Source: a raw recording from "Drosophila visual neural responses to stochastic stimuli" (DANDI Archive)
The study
The authors changed ion channel expression in single cell types of the Drosophila motion-detection circuit to ask how the timing of excitatory and inhibitory inputs sets the speed tuning of direction-selective T4 and T5 cells. T4 receives excitation from Mi1 and Tm3, and inhibition from Mi4 and the amacrine cell CT1.

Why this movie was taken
It is one of many recordings of the circuit's neurons in living flies viewing visual stimuli, with and without manipulations. This female, labelled Tm3_GC6f_Mi1, is a genetic control going by its label: Mi1 driver, no manipulation. Two-photon imaging (930 nm) of the optic lobe shows Tm3 neurons with GCaMP6f (brighter when calcium rises). One grey panel, fixed contrast, enlarged 2x, lightly smoothed. The 195 frames (0 to 59.69 s, clip time) each average 4 raw frames, about 0.31 s apart at the stated 13 Hz (a series header says 3 Hz, taken as an error), so faster changes are blurred. It is a mid-session excerpt; stimulus content and times are not stored. Frames appear already motion-corrected; jumps or black margins may remain. Bleaching is uncorrected. Horizontal stripes or uniform flicker are probably stray stimulus light. Scale unknown; orientation may be rotated or mirrored.

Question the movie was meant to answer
Does Tm3 calcium fluorescence change during this minute, and if so where, when and in what pattern?

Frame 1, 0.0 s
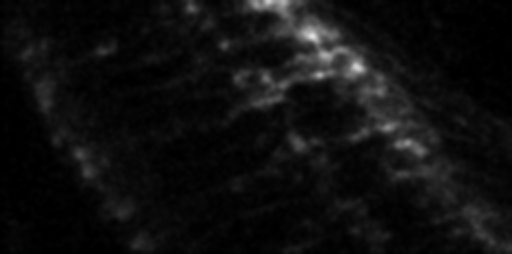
Tm3 neurons are columnar cells that carry light-increment (ON) signals through the medulla. In other work, their dendrites in the outer medulla collect input, mainly from the lamina cell L1, and their axons cross to layers 9 and 10, where they excite T4 dendrites alongside Mi1, before continuing to the lobula. T4 becomes direction-selective by combining this fast excitation with differently timed inhibition from Mi4 and CT1. Because the Mi1 driver here carries no manipulation, this fly should report how Tm3 behaves in a normal circuit, and the experiment asks when its calcium rises and falls during visual stimulation.

The Tm3 population appears as two arbor layers joined by thin, roughly parallel neurites, as expected for repeated columns cut lengthwise. The brighter, knotted band is probably the outer arbors, and the fainter beaded band the deep terminals near T4, though orientation is not given. The large dark gap between neurites could be unlabelled tissue or a trachea.

GCaMP6f is brightest in a few varicosities of the knotted band, but one frame cannot separate high calcium from dense labelling or more indicator. This is therefore a starting level, not evidence of a response.

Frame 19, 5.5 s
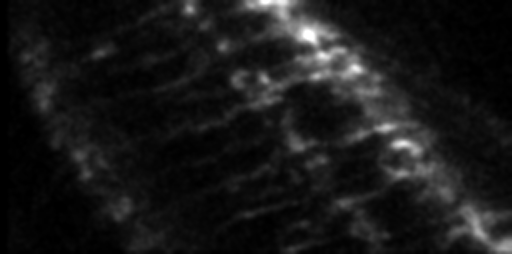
The Tm3 population probably passes from a low-calcium phase into a shared rise. GCaMP6f brightens briefly in the curved arbor beyond the gap at 2.2 s, while the rest of the outer band dims and stays low until 4.0 s. The near-side columns, toward the end away from the gap, then more than double their signal between 4.0 and 4.6 s. The columns farthest beyond the gap follow only at 5.5 s. Because medulla columns map visual space, this staggered order would fit light reaching different columns in turn, but without stimulus times that is a guess.

The neurites linking the layers and the presumed deep terminals rise too, and the terminal layer ends about half above its starting level. That is expected if depolarization spreads down the axons and opens calcium channels.

The deep layer also changes from a tight beaded row to broader patches as the rise begins, so a small focus shift remains a serious contributor. Stray light is less likely, since the unlabelled margins gain almost nothing.

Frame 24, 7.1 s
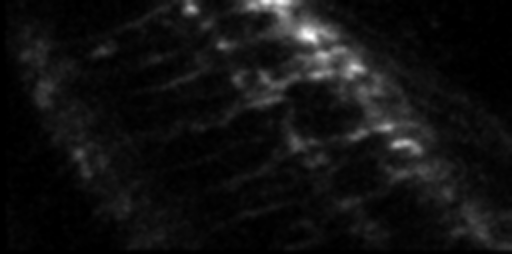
Tm3 calcium probably falls back in part of the column array while the near-side columns stay raised. Beyond the gap, GCaMP6f in the farthest columns drops steeply between 5.5 and 6.2 s and stays low. The curved arbor next to the gap peaks slightly later, at 5.8 s, then dims. Columns toward the opposite end dip and partly recover, and remain about twice as bright as at 4.0 s. A fall within about 0.6 s in only some columns would fit a transient ON response that differs between parts of visual space, with calcium being cleared and GCaMP6f unbinding it.

The presumed deep terminals lose roughly a quarter of their signal, similar to many outer arbors, so reduced output to T4 is possible, though T4 is not recorded.

Focus drift is still an alternative: the ring below the curved arbor loses its far side while the bright arc persists, and some linking neurites fade as one near the opposite end sharpens. A calcium drop alone would not easily make those neighbours diverge.

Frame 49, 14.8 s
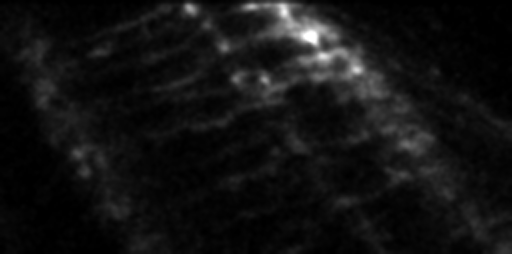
The near-side Tm3 columns probably drop to a low-calcium state for about five seconds and then switch back on. GCaMP6f in their outer arbors peaks at 9.2 s, falls over about a second to 10.2 to 10.5 s and stays low until 14.5 s. The linking neurites on that side fade with it, and the presumed deep terminals at the same end lose about a quarter. Within 0.3 s, at 14.8 s, the near-side arbors then brighten by more than half, while the curved arbor and the columns beyond the gap dim. This second step up comes about 10 s after the first, at 4.3 s. A high phase of five seconds followed by a low one of similar length would fit a timed stimulus driving some columns, but two steps are too few to be sure.

The tissue also moves: the curved arbor becomes a diffuse patch, near-side neurites sharpen, and the terminals are a crisp beaded row in the low phase. Rising calcium can make dim processes visible, but it would not easily blur their neighbours, so brain movement probably accompanies the switch.

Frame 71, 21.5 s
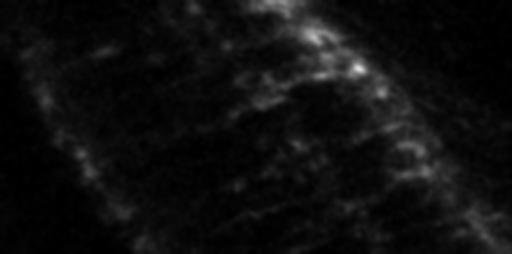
The near-side Tm3 columns probably hold raised calcium for a second five-second period and then shut off. After a brief dip to 15.7 s, GCaMP6f jumps back at 16.0 s, stays high and peaks at 19.4 s. It then falls by almost half by 20.6 s, a decline spread over about a second that fits calcium being pumped out and the indicator unbinding it. The linking neurites and the presumed deep terminals at the same end fade in parallel. The columns farthest beyond the gap instead stay slightly raised at 20.3 s, so the fall is not shared by the whole array, and stray light cannot explain it.

This high phase resembles the one from 4.3 to 9.5 s, and the two falls are about 10 s apart, which strengthens the case for a timed drive. The stimulus itself is still unknown.

Movement accompanies the fall: many linking neurites vanish while the terminals tighten into a crisp beaded row, as at 11 to 12 s, and the curved arbor re-forms by 21.5 s. A repeated brain position therefore exaggerates or mixes with the calcium change.

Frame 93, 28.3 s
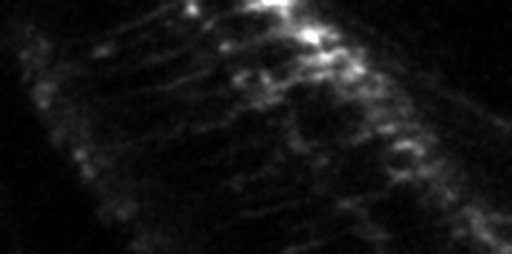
The near-side Tm3 columns probably stay in their low-calcium state until 25.5 s and then rise a third time. GCaMP6f in their outer arbors is low and flat, while the curved arbor beyond the gap brightens briefly around 24.3 s on its own. The near-side arbors step up at 25.8 s, sag until 26.8 s, then climb in steps to 28.3 s, when the arbors on both sides of the gap are bright. The hesitant start puts this onset 11 to 12 s after the one at 14.8 s, somewhat later than a strict 10 s repeat.

The deep terminals rise as well. At 28.3 s the layer at the near-side end is about half brighter than at 21.5 s, mostly because signal appears between beads whose peaks hardly change. That could be more Tm3 terminals becoming active, which would increase excitation of T4, or a different depth of the layer coming into view.

The linking neurites sharpen as the curved arbor blurs at 26.2 s, so movement contributes. The unlabelled margins barely change, which argues against stray light.

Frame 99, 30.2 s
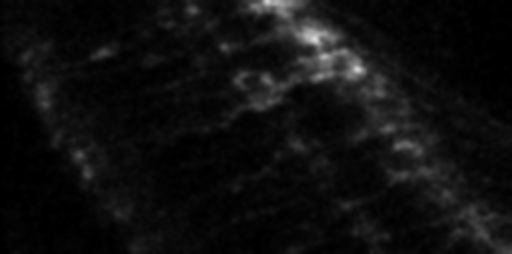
Tm3 calcium probably stays raised in the near-side outer arbors for a little over a second, then falls. GCaMP6f in the brightest arbors holds until 29.5 s, apart from a brief dip at 28.6 s, then drops by about a third over two successive frames to 30.2 s. The curved arbor beyond the gap dims slightly in the same step. Arbors bordering the gap keep nearly the same outline as they fade, which fits calcium being pumped out and the indicator unbinding it. This fall starts about 10 s after the one near 20 s, so the rhythm seen in the earlier cycles continues, although this high phase was shorter and began late.

The presumed deep terminals dim too, by about a fifth, so a fall in Tm3 output to T4 is possible, though T4 is not recorded.

Movement still contributes: several linking neurites at the end away from the gap fade, while the looped arbor on the near side and the terminal row sharpen, repeating the view at 20.3 s.

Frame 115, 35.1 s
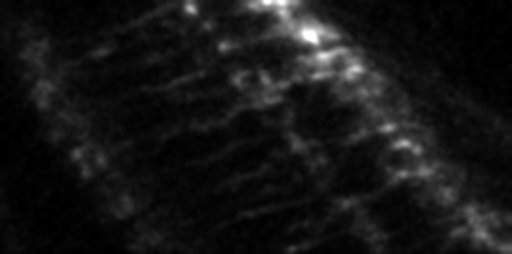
The near-side Tm3 columns probably stay in a low-calcium state for about four seconds and then switch on again. From 30.5 to 34.5 s GCaMP6f in their outer arbors is low, with a small gain around 33.5 to 33.8 s. The curved arbor beyond the gap brightens briefly by 31.7 s and again at 33.8 s, so these columns follow their own time course. At 34.8 s the near-side arbors gain more than half their signal within a single 0.3 s step, and the farthest columns beyond the gap flash at 35.1 s.

This is the fourth such step, about 20 s after the one at 14.8 s, and a repeated timing of this kind is better explained by a timed input than by chance brain movement. The presumed deep terminals at the near-side end also gain about a third to a half, as expected if depolarization spreads along the whole cell.

The tissue moves with the step: linking neurites sharpen and the terminals loosen from a tight beaded row into broader patches. Part of the terminal gain may therefore be a new depth, and stronger output to T4 is only suggested.

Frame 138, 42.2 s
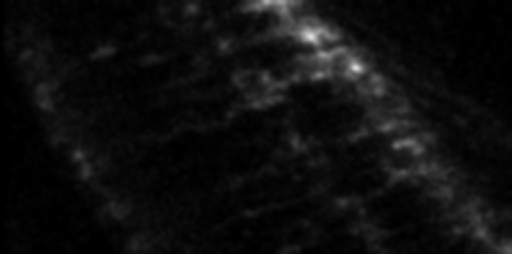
The near-side Tm3 columns probably hold raised calcium for five seconds after their step at 34.8 s and then shut off, the clearest cycle so far. GCaMP6f dips slightly by 36.3 s, recovers by 37.2 s, peaks around 39.7 s on both sides of the gap, then falls in stages to 40.9 s and stays low. Between 39.7 and 40.9 s the arbors bordering the gap and the curved arbor beyond it keep nearly the same outlines, and the presumed deep terminals dim with them by about a third. A parallel fall is expected if Tm3 depolarization ends along the whole cell, and reduced excitation of T4 could follow, though T4 is not recorded.

The fall begins about 10 s after those near 20 and 30 s, so high and low phases of roughly five seconds each now recur regularly. That fits stimulus periods alternating with pauses, although the stimulus times are not stored.

Movement is not excluded: by 42.2 s the terminals narrow into a thin row and many linking neurites fade, as in the earlier low phases.

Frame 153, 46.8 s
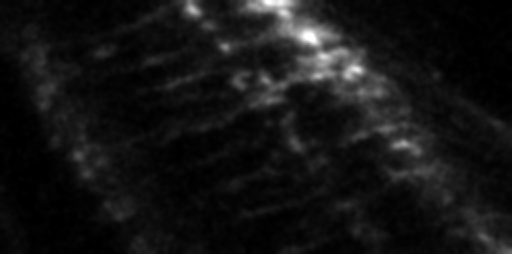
The near-side Tm3 columns probably switch on for a fifth time at 45.8 s, after about five seconds at low calcium. Until 45.5 s GCaMP6f in their outer arbors stays low, while the curved arbor and linking neurites beyond the gap brighten at 44.3 to 44.9 s and fade again, a separate event in other columns. Between 45.5 and 45.8 s the near-side arbors nearly double. They dip at 46.2 s and reach their interval peak at 46.8 s with similar outlines.

The presumed deep terminals rise in the same 0.3 s step, by more than half, and gain again by 46.8 s. A joint increase fits depolarization opening calcium channels along the whole cell. If real, it could increase excitation of T4, which is not recorded. The step comes 11 s after the one at 34.8 s, close to the earlier spacing.

The unlabelled margins barely change, arguing against stray light. Movement still contributes, since linking neurites sharpen, a faint strand appears outside the outer band, and the terminals become broad patches rather than the thin row of 42.2 s.

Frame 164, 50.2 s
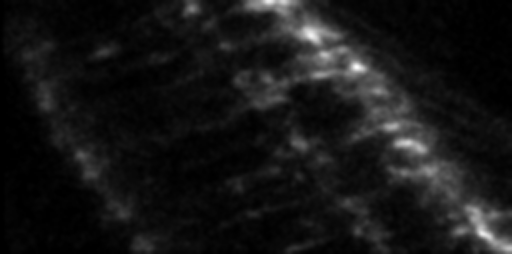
The near-side Tm3 columns probably keep raised calcium until 49.8 s and begin to shut off at 50.2 s, just as the columns beyond the gap flash. After 46.8 s GCaMP6f dips briefly across the field, but the near-side arbors stay well above their low level, so the rise at 45.8 s was sustained for about four seconds. The curved arbor fluctuates more, recovering at 48.6 to 48.9 s and dimming again at 49.5 s.

At 49.8 s the outer arbors on both sides of the gap and the presumed deep terminals rise together. By 50.2 s the two sides part: near-side arbors and their linking neurites fall by about a quarter, while the farthest columns beyond the gap become a sharp, bright strand. Opposite changes fit different columns being driven at different times, and exclude a field-wide light change. The near-side fall again comes about 10 s after the previous one.

The brain also moves, because the terminals tighten into a beaded row and near-side neurites fade from view. Some of the far flash may therefore be a new plane, and stronger drive to T4 is not shown.

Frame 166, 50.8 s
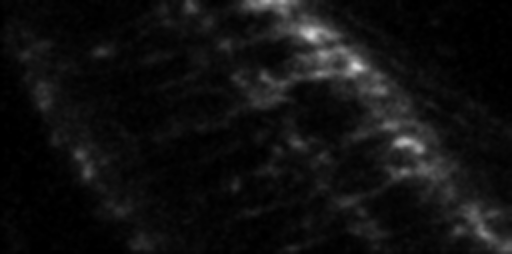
The Tm3 population probably loses calcium signal here in two ways: the near-side columns complete their fall to the low state, and the flash beyond the gap decays. GCaMP6f falls most in the farthest columns, where the sharp strand loses about half its signal by 50.8 s and becomes a diffuse patch. The curved arbor and the arbor bordering the gap's far edge lose about 30%, mostly by 50.5 s, and the curved arbor keeps its outline. Near-side arbors and the presumed deep terminals lose about a fifth. A decline over 0.3 to 0.6 s fits calcium clearance after a brief depolarization, and unequal losses fit columns that were driven differently.

Movement is also involved. A linking neurite sharpens below the curved arbor by 50.8 s, joining its ring to the deeper medulla, while the nearby strand blurs, and falling calcium would not bring a neurite into view. The share of each cause cannot be separated in these two frames, so reduced drive to T4 is not shown.

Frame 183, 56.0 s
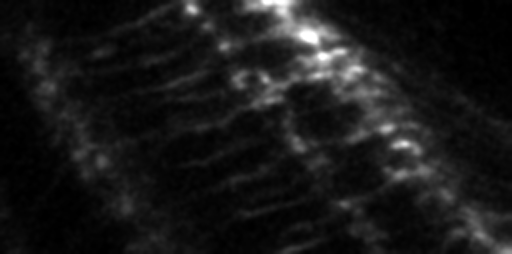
The near-side Tm3 columns probably spend about four seconds at low calcium and then switch on for a sixth time. GCaMP6f in their outer arbors is low from 51.7 to 54.8 s, while columns beyond the gap brighten unevenly around 52.3 s. The near-side arbors then rise at 55.1 s, have doubled by 55.4 s and reach more than twice their low level by 56.0 s. This onset comes about 9 s after the one at 45.8 s, so the alternation of high and low phases continues.

The columns beyond the gap and the curved arbor join more gradually and are also bright at 56.0 s. The presumed deep terminals gain more than half their signal, largely as diffuse patches between the beads. If this is calcium along whole cells, excitation of T4 could rise, but T4 is not recorded.

Refocusing contributes: the curved arbor blurs and re-forms during the low phase, linking neurites sharpen across the array with the rise, and the terminals change from a beaded row to patches, much as at 35.1 s. The unlabelled margins barely change, arguing against stray light.

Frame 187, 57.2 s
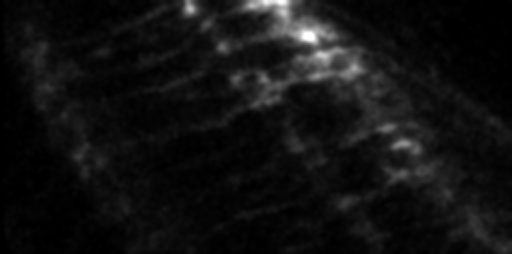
Tm3 calcium probably falls in the columns beyond the gap while the near-side columns stay in their high state. GCaMP6f in the farthest columns peaks at 56.3 s and then loses more than half by 57.2 s, and the curved arbor falls almost as much after a small recovery at 56.9 s. The brightest near-side arbors lose only about a tenth and their linking neurites remain distinct, while the arbors nearest the gap lose more. The high phase that began at 55.1 s has therefore not ended. The curved arbor and those bordering the gap keep similar outlines as they dim, and the presumed deep terminals fade too, most strongly at the end opposite the bright arbors. A brief response in some columns and a lasting one in others could produce this, with calcium clearing first where the drive stops.

A tilt of the tissue could also move one end out of focus, since arbors along the gap's outer side and linking neurites beyond it nearly disappear. Movement therefore remains an alternative for the loss beyond the gap, and a change in excitation of T4 is not shown.

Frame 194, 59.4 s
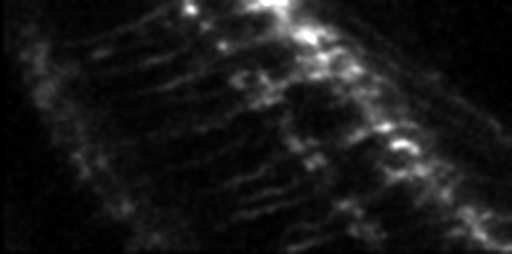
Tm3 calcium probably stays raised in the near-side columns while the columns beyond the gap switch from low to bright at the very end. From 57.2 to 59.1 s GCaMP6f in the near-side arbors holds at about twice its level before 55.1 s, with a small peak at 58.5 s, so their high phase has now lasted about four seconds. Beyond the gap the signal is low over the same time. Between 59.1 and 59.4 s the curved arbor and the farthest columns roughly double, the arbors along the gap's outer side brighten, and the presumed deep terminals gain about a third. Near-side arbors rise only by about a tenth. The curved arbor keeps its outline, as expected if depolarization opens calcium channels, and a sustained signal in one group of columns with brief ones in another would fit drive from different places in visual space.

The tissue shifts as well: several parallel linking neurites appear beyond the gap while a long one on the near side breaks up. The columns that recover are largely those lost at 57.2 s, so tissue tilt remains an explanation for both changes. Increased excitation of T4 is not shown.

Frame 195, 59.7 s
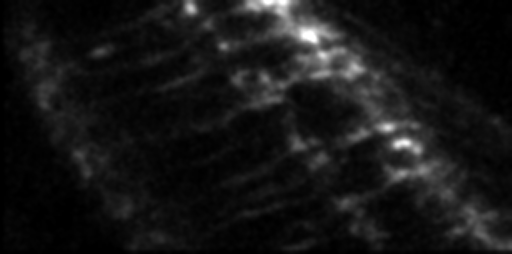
Tm3 calcium shows no clear new event in this last 0.3 s. GCaMP6f slips by about a tenth in most outer arbors and the presumed deep terminals, and by about a quarter in the farthest columns. The curved arbor beyond the gap keeps most of its brightness, so the rise at 59.4 s has not fully reversed. Neighbouring neurites change in opposite directions, which points to continued brain movement.

Over the minute, the near-side columns alternate between high and low fluorescence about every 10 s, roughly five seconds each way. They step up near 4.3, 14.8, 25.8 to 27.1, 34.8, 45.8 and 55.1 s, and fall near 10, 20, 30, 40 and 50 s. The linking neurites and the deep layer at the same end follow, whereas columns beyond the gap mostly show brief, unrelated rises. Such regular timing in only part of the array suggests visual responses. On average the visible arrangement of the terminals switches back within about 0.3 s at each fall, while the outer arbors take about a second to fade, as calcium clearance would. Movement thus shares the rhythm but probably does not explain all of it. The stimulus and T4 were not recorded.

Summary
Tm3 neurons carry ON signals through the medulla. In other work, depolarization raises their calcium, and their deep terminals excite T4 alongside Mi1 (PMC5435463). In this unmanipulated control fly, GCaMP6f in the near-side columns alternated between a low and a high state about every 10 s, roughly five seconds each way. It stepped up near 4.3, 14.8, 25.8 to 27.1, 34.8, 45.8 and 55.1 s, and fell near 10, 20, 30, 40 and 50 s. Outer arbors at that end were about 1.4 to 1.8 times brighter in the high state, and the linking neurites followed. The deep layer at the same end was about a third brighter, mostly between beads whose peaks hardly changed.

Columns beyond the gap did not share this rhythm. They brightened briefly, most strongly at 5.5, 50.2, 56.0 to 56.3 and 59.4 s, and the curved arbor also at 2.2 s. The brain moved slightly with the near-side rhythm, so neurites and terminals changed appearance at each switch. T4 was not recorded.

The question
Yes. Tm3 fluorescence changes throughout the minute, in two patterns. Near-side columns, from outer arbors to the deep layer, follow a 10.1 s cycle that explains about two thirds of the variation at the brightest end. Columns beyond the gap show brief, irregular rises. Three other control recordings of the dataset also have their strongest rhythm at 10.0 to 10.1 s, weakly in one, so a timed stimulus is the likely driver, although its times are not stored. Stray light is unlikely, because unlabelled margins barely change and the two column groups differ.

How much of the cycle is calcium is not fully settled, because movement shares its timing. At the falls the visible arrangement of the terminals switches back within about 0.3 s, but the outer arbors fade over about a second, as expected from calcium clearance. In one other fly of this genotype, the same rhythm appears with much less displacement. A real calcium response is therefore probable in the near-side outer arbors, and less certain in the deep terminals. Bleaching was not evident.

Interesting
1. Only part of the column array followed the 10 s cycle. Near-side columns probably view the region where the stimulus drove Tm3 most steadily. Confidence is moderate. Mapping each column's receptive field with small flashes and logging stimulus times would test it.

2. The curved arbor and columns beyond the gap gave brief rises outside the cycle, as at 2.2 and 24.3 s. They could be driven by local features of the stimulus that reach them at other times. Confidence is low to moderate, because tilt could bring these arbors in and out of focus. A calcium-independent red marker and fast volumetric imaging would separate the two.

3. The brain moved in step with the near-side signal. The fly may react to each stimulus with muscle contractions, and arousal might also change Tm3 calcium. The shared timing is well supported, the behavioural cause moderately likely, and the arousal link speculative. Filming the fly while tracking a red marker, then blocking octopamine signalling, could separate these.

